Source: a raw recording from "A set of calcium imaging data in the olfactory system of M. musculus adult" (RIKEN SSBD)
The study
In vivo two-photon GCaMP imaging at several levels of the adult mouse olfactory system, comparing activity during nasal airflow (natural breathing, artificial sniffing or continuous flow) and during odors at several dilutions.

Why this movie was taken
It is one of a series pairing two amyl acetate/valeraldehyde mixtures with periodic or continuous airflow. Here the label gives mixture 'AAval' at 1:100000 (proportions unknown) with periodic airflow, one artificial sniff per 0.6 s (inferred). The tissue is olfactory bulb, mitral/tufted cells, probably their dendrites in glomeruli (inferred); the GCaMP variant is not recorded. Both panels show the same 509 x 24 µm strip, 0.66 µm per pixel. Top: fluorescence in gray, lightly smoothed. Bottom: dF/F against the mean of 41-46 s, blurred by 4 µm; black no change, red +30%, yellow +80%, white +150% or more, blue -25%, cyan -50%. The 188 frames, 0.106 s apart, each average 3 scans and cover 41.0-60.8 s of a 315 s recording. Stimulus times are not recorded; the first of six odor presentations is estimated at about 48 s from sampled trials of the series. There is no motion or bleaching correction, and detector offset is not subtracted.

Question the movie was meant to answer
Does mitral/tufted cell fluorescence in this strip change with the airflow or around the estimated odor time, and if so where, when and in which direction?

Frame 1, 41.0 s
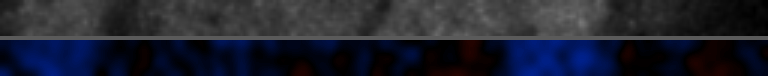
This strip probably crosses a row of glomeruli in the olfactory bulb. In each one, the axons of olfactory sensory neurons that express the same receptor release glutamate onto mitral and tufted cell dendrites. Those cells carry the signal on to cortex, while periglomerular and short-axon cells shape it through inhibition. GCaMP brightens when spikes and synaptic input raise calcium in the dendrites. In other studies, airflow alone can drive these circuits, because many sensory neurons also respond to mechanical pressure, so glomeruli can pulse with each sniff before any odor arrives. The experiment asks how a very dilute amyl acetate/valeraldehyde mixture adds to that rhythm, which here is probably one sniff per 0.6 s.

The labelled neuropil forms patches of resting fluorescence separated by dim gaps, perhaps vessels or periglomerular cell bodies. Two patches, each roughly 60-70 µm wide and so about the size of a glomerulus, sit clearly below their own 41-46 s mean: the brightest one, beside the dim end of the strip, and one near the opposite end. Most tissue between them is close to baseline. Their dendrites may be in a calcium trough between sniffs, but one frame cannot separate that from slow drift or movement. The odor is not expected until about 48 s.

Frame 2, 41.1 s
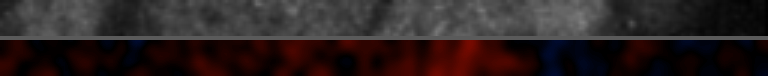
Calcium probably rises in mitral/tufted dendrites across several glomeruli at once, as expected if a sniff's inflow drives many sensory neurons together and their glutamate depolarises the dendrites. Within about 0.1 s, most of the strip moves from near or below its mean to modestly above it. The neuropil next to the brightest patch reaches the highest level. The two patches that started low also recover: the far one reaches about baseline or just above, while the brightest one climbs but stays slightly below its mean, so it may peak later in the sniff.

Such a fast reversal makes slow drift or bleaching a poor explanation for the earlier low signal. The dim end shows only a weak, mixed change, which argues against a uniform brightness shift, though a small focus change from breathing or pulse could still contribute. A sniff-locked response should repeat in the same glomeruli about every 0.6 s. The odor is not yet expected.

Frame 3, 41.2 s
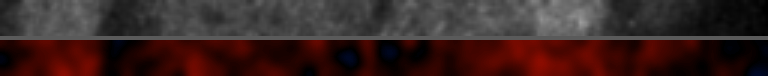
Mitral/tufted dendrites in the two initially low patches now probably reach their part of the sniff response, slightly after the tissue between them. The brightest patch crosses from just below its mean to modestly above it, still short of +30%, and the far patch rises to a similar level. Meanwhile, part of the middle neuropil that was high 0.1 s ago falls back toward baseline, with a few small spots dipping just below it. This supports the earlier guess that the brightest patch peaks later.

Glomeruli can differ in this way when their sensory neurons respond to airflow with different delays, or when periglomerular and short-axon inhibition holds back some dendrites longer. Which applies here cannot be told. The edge of the brightest patch stays in place as it brightens, so sideways movement is an unlikely cause, though a focus change remains possible. Only repetition at the sniff interval would confirm this staggered order; the odor is still not expected.

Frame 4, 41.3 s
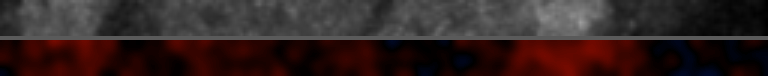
Calcium in the mitral/tufted dendrites of the brightest patch stays high, at about +12%, while the neuropil beside it on the middle side falls back almost to its mean. The two were close in level 0.1 s ago, so the sniff response, if that is what this is, now outlasts its neighbour's in this glomerulus. That fits the later peak suggested earlier. Longer-lasting sensory input or weaker periglomerular inhibition could each keep these dendrites active; GCaMP's slow decay could also prolong the signal, though it would not by itself explain why neighbours differ.

The far patch holds its modest rise, slightly weaker. The small dips in the middle neuropil noted at 41.2 s have largely gone, while others appear nearby and at the dim end, so they were probably noise rather than local inhibition. The contrast between neighbours argues against a uniform brightness change, but a local focus shift is still possible.

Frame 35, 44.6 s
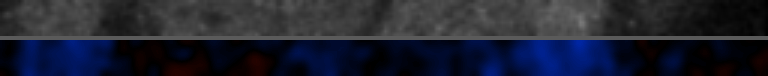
The mitral/tufted dendrites are back in a trough much like the one at 41.0 s, after six regular pulses. The brightest and far patches sit about 10% below their means while the tissue between them is closer to baseline. The pulses come every 0.60 s in both patches, which is the inferred sniff interval. The same strip shows no such rhythm in recordings made under continuous airflow, so the sniffs probably drive it rather than the animal's own breathing. The state of the tissue is otherwise unchanged before the expected odor.

Both patches fall from about +10% at 44.3 s to about -10% by 44.5 s, probably as sensory input wanes and calcium is cleared. That is quick for many GCaMPs, so small focus movement driven by the pressure pulses may add to it, although the tissue hardly shifts sideways and the dim end barely changes.

Over these six cycles the middle neuropil and the brightest patch's neighbour lead the brightest patch by about 0.07 s on average. The brightest patch therefore does tend to pulse later, as if its airflow input arrives later or is held back longer, although single cycles vary.

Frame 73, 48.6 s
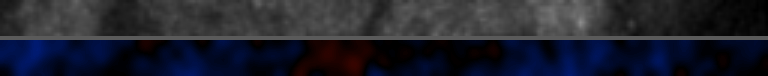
Mitral/tufted dendrites are again in a trough after seven more pulses, still 0.6 s apart in all zones, so the rhythm has kept the inferred sniff interval up to the expected odor. One middle stretch of neuropil, beside the dark gap, has fallen from about +11% at 48.4 s but stays slightly above its mean. In the earlier troughs it went below its mean, by about 2-11%. This higher floor could be prolonged sensory input or an early odor response, since odor was estimated at about 48 s. One cycle cannot decide, and the preceding rise, only modest, shows no odor-sized surge.

The usual order is blurred in this cycle. The brightest patch is already high at 48.3 s, and the middle stretch and the far patch rise by 48.4 s. Over the seven cycles the middle still leads the brightest patch, by about 0.04 s on average, so the order is a tendency with cycle-to-cycle variation.

Such variation could come from changing sensory input or local inhibition. Focus movement in step with the pressure pulses remains an alternative for part of the near-simultaneous fall across the strip.

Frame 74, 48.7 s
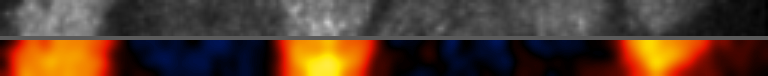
Mitral/tufted dendrites in three glomerulus-sized zones now respond strongly, most likely to the odor's arrival, estimated at about 48 s. In one frame (about 0.1 s), the far patch jumps from below its mean to about +55%, and the middle stretch and a wedge of neuropil beside the dim end average about +60%, with parts of the middle near +90%. Probably the sensory neurons feeding these glomeruli carry receptors sensitive to amyl acetate, valeraldehyde or both, and their glutamate drives synchronous firing.

The neuropil between the zones, including most of the patch that was brightest at rest, stays near or slightly below its mean. Such large rises with sharp, glomerulus-scale borders make focus movement an unlikely main cause here, whatever it contributed to the earlier pulses. The slight dips were mostly already present at 48.6 s, so they do not show new lateral inhibition.

The middle zone's earlier small rise may have been the response's onset. A strong sniff response is an unlikely alternative, because the same three zones respond at nearly the same time (48.9-49.0 s) in recordings of this strip under continuous airflow. Stimulus times are still not recorded.

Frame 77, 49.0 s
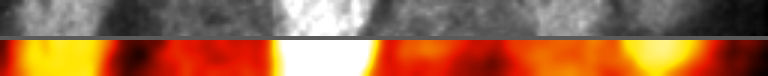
Odor-sized activity now spreads beyond the three leading zones: mitral/tufted dendrites in the neighbouring glomeruli join about 0.1 s later and more weakly. At 48.8 s the middle zone exceeds +150%, while the patch brightest at rest jumps from about its mean to roughly +50%. All measurable zones peak near 48.9 s, the far patch at about +98%, the wedge at about +113% and the brightest patch at about +66%, then ease by 49.0 s. The middle stays beyond the scale, so its own decline could be hidden.

The leaders' receptors are probably more sensitive to the mixture, bringing their dendrites to threshold earlier in the sniff; in other studies, stronger glomerular inputs often respond sooner. The followers rise when their next airflow pulse was due, and such a pulse may be part of their signal. The brightest patch's rise, however, is about five times its usual pulse of about +12%, so odor drive probably adds most of it. Lateral excitation or out-of-focus light from the leaders could also contribute to the weaker rises.

No zone shows suppression here, though inhibition may still limit the weaker responses. The early decline probably reflects waning input and feedback inhibition.

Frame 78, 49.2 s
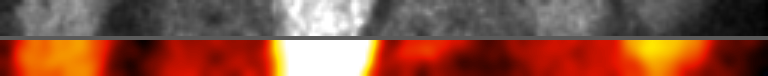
Mitral/tufted dendrites are relaxing after the odor-sized burst, probably because sensory input wanes between sniffs and feedback inhibition curbs glutamate release and firing. In about 0.1 s, the far patch eases from about +78% to +52% and the wedge from about +80% to +54%, each losing about a third. The middle zone still exceeds the dF/F scale, but its raw fluorescence has dimmed and its texture shows again, so the decline suspected at 49.0 s is real here.

The patch brightest at rest halves, from about +50% to +25%, while the other neuropil loses about a third to a half and remains some 10-25% above its mean. Part of its faster loss may be the end of an ordinary airflow pulse or a focus shift added to the odor response. The far patch and wedge fall too fast for a slow GCaMP tail to dominate, so most of their calcium follows the changing input.

Peaks near 48.4 and 48.9 s lie about 0.5-0.6 s apart, which fits the sniff rhythm, though the odor may have shifted the second peak.

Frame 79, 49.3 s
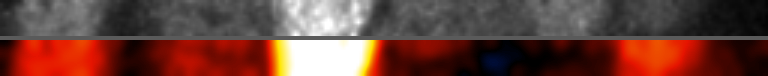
Mitral/tufted dendrites continue towards a trough between sniffs, but unevenly: the middle glomerulus keeps a large calcium load while the others empty quickly. In about 0.1 s the far patch falls from about +52% to +32%, the wedge from about +54% to +33%, and the patch brightest at rest from about +25% almost to its mean. The middle zone stays beyond the dF/F scale, though its raw fluorescence dims further. The neuropil between it and the far patch keeps much of its modest rise.

These two leaders and the brightest patch each lose about 20 points, so a shared sniff-locked pulse is probably ending on top of a longer odor response; focus movement could add to this. The low point comes about 0.6 s after the trough at 48.6 s, one cycle later. Odor delivered in brief puffs at that spacing would give the same dip, so the sniff need not be its only cause. A larger calcium load, stronger drive or near-saturated GCaMP could each keep the middle zone high. One small spot dips slightly below its mean, too weak and local to show lateral inhibition.

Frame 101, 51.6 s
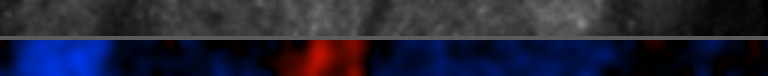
Mitral/tufted dendrites fired a second odor-sized burst and have since largely left that state, but the glomeruli do not recover alike. At 49.5-49.6 s the far patch returned to about +92%, the wedge to about +108% and the patch brightest at rest to +44%, about 0.5-0.6 s after the first peak. Recordings of this strip under continuous airflow show two similar peaks, so pulsed odor delivery may set the spacing. Odor input then probably ended. The wedge returned to about its mean, while the middle zone fell from beyond +150% to about +12%, a slow calcium tail or weak continuing drive.

The far patch instead overshot. It crossed its mean near 50.1-50.2 s, reached about -15% by 50.5 s and has stayed 15-20% below since. That is deeper than its usual troughs near -10%, and its pulses nearly vanished, from swings of about ±10% to ±2%, while the brightest patch kept its full ±12% rhythm. This is therefore a local suppression, not just a trough phase, drift or focus shift.

A similar dip follows odor in another periodic-airflow recording but is nearly absent under continuous airflow. Sensory neurons adapted by odor may have stopped responding to airflow; in other work, calcium suppression in these cells usually came with reduced glutamate input (PMC8059884). Inhibition by periglomerular or granule cells is also possible.

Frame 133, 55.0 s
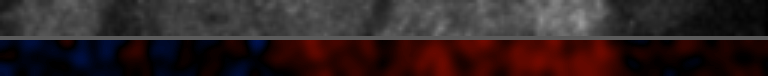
The weak airflow rhythm is returning to the far patch, and the odor's calcium load has cleared from the middle zone. Mitral/tufted dendrites in the middle reached their mean by about 52.2 s, so the residue was a slow tail or fading drive that has since ended.

The far patch's pulses regrow step by step. Their peaks climb from about -10% at 52.0 s to about the mean at 53.8 s, then stay at or just below it, while the troughs ease only from -20% to -16%. Its dendrites are regaining airflow drive, yet their average calcium is still about 9% low. Recovering sensory neurons or fading inhibition could both do this; the brightest patch pulses normally throughout, so general drift or focus loss is unlikely.

The latest pulse spreads in stages. The middle zone begins to rise at 54.8 s while the patch brightest at rest is still well below its mean; by 55.0 s that patch and its neighbouring neuropil have risen to about +10%, and the far patch has climbed from -16% to just below its mean. The middle leads the brightest patch by about 0.09 s on average over this interval, as expected if airflow input reaches glomeruli with different delays.

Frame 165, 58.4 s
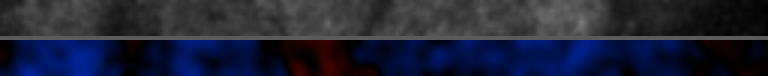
The mitral/tufted dendrites have kept the 0.6 s rhythm with no sign of the odor-sized load, and the far patch is still recovering. Its pulse peaks now cross the mean, reaching about +5% at 56.8 s, and its swings are nearly back to their early size, but its troughs still go to about -15% and its average stays about 6% low. Airflow drive has therefore returned before the resting level has, which suggests that adaptation of sensory input or inhibition fades slowly; slow local bleaching could account for part of the remaining deficit.

A modest rise across much of the strip at 58.0 s gives way to a broad trough, with the far patch and the patch brightest at rest about 13% below their means by 58.3 s. At 58.4 s the middle zone has already climbed slightly above its mean while both patches remain low. It led in the same way at 54.8 s, six sniffs earlier, and leads the brightest patch by about 0.07 s on average over this interval. Faster or more sensitive airflow input could explain this lead.

The near-simultaneous dimming leaves some focus movement possible, but the middle's separate rise is harder to explain that way.

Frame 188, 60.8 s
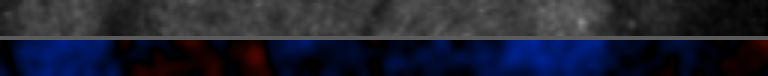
The mitral/tufted dendrites still pulse weakly every 0.6 s about 12 s after the odor-sized burst, with no second odor-sized episode in these frames. Most of the strip drops below its mean within 0.1 s after 60.5 s. The patch brightest at rest sinks deepest, to about 17% below at 60.7 s, and is only partly recovered at 60.8 s.

The far patch has nearly recovered. Its peaks reach about +10% at 59.2 s and +6% at 60.4 s, and its swing is back to its early size, although its average is still about 2-3% low. Its airflow drive has thus outlasted the suppression, and permanent loss or bleaching of its signal is unlikely.

The usual leader is not first in every cycle: at 60.8 s a part of the neuropil between the far patch and the middle zone rises to about +5-10%, while the middle stays slightly low. On average the middle still leads the brightest patch by about 0.06 s over this interval, so variable sensory input or local inhibition probably shifts the order from sniff to sniff. Small focus changes in step with the pressure pulses could contribute, which the near-simultaneous drop keeps plausible.

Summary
In each glomerulus, sensory neuron axons probably excite mitral/tufted dendrites, whose calcium GCaMP reports, while local interneurons limit the response. From 41.0 s the dendrites pulsed weakly across most of the strip, about 13 times before 48.6 s in the far patch. The period was 0.60 s in every zone, matching the inferred sniff. The middle zone led the patch brightest at rest by about 0.07 s on average.

At 48.7 s, three glomerulus-sized zones responded strongly, probably to odor: the middle zone exceeded +150%, and the far patch and the wedge reached about +100-115%. Neighbours followed more weakly. The burst had two peaks, near 48.9 and 49.5 s, with a dip at 49.3 s. The far patch crossed its mean at about 50.1 s and then averaged about 17% below it until about 52 s, with its pulses almost lost. Its pulse peaks regained the mean at about 53.8 s and passed it from about 56-57 s; its average was nearly restored by 60 s. The middle zone still held about +12% at 51.6 s.

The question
The movie answers largely yes. Fluorescence rises and falls with a 0.6 s rhythm in all zones, by about ±10-12% in the far and brightest patches and less elsewhere. Two recordings of the same strip under continuous airflow lack this rhythm, so sniff pulses rather than the animal's breathing probably drive it. Sideways movement is under 0.1 µm at this rhythm, but focus movement caused by the pressure pulses cannot be excluded.

Near the estimated odor time, large, zone-specific increases begin at 48.7 s. The same three zones respond between 48.9 and 49.0 s in the other three recordings, with or without sniffs, so odor is the likely cause. A decrease follows in the far patch. Stimulus times are missing and only one presentation per recording is seen. Detector offset makes the percentages minimum estimates.

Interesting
1. The far patch is suppressed after odor: it sinks below its usual troughs, and its pulses shrink from ±10% to ±2% and regrow over several seconds, while the brightest patch keeps pulsing. A similar dip follows odor in the other periodic recording but is nearly absent under continuous airflow. The odor may have adapted the sensory neurons, removing their airflow drive; in other work, suppression in these cells usually came with reduced glutamate input (PMC8059884). Interneuron inhibition remains possible. I am confident of the dip, unsure of the cause. Imaging sensory terminals alongside the dendrites, with and without GABA receptor block, could separate them.

2. Airflow and odor sensitivity seem to differ: the patch brightest at rest has the largest pulses but reaches only about +66% during the burst, and +7 to +26% in the other recordings, whereas the middle zone pulses least of the three (about ±5%) and responds most to odor. Mechanical and chemical responses may depend on different properties of the sensory neurons. Moderate confidence, since focus movement could enlarge the pulses; test with graded airflow and each odorant alone.

3. The burst's two peaks, 0.5-0.6 s apart, also appear under continuous airflow, so sniffs are not needed to produce them. Pulsed odor delivery probably sets them. Moderate confidence; recorded valve times, or a steady odor step under each airflow pattern, would test this.

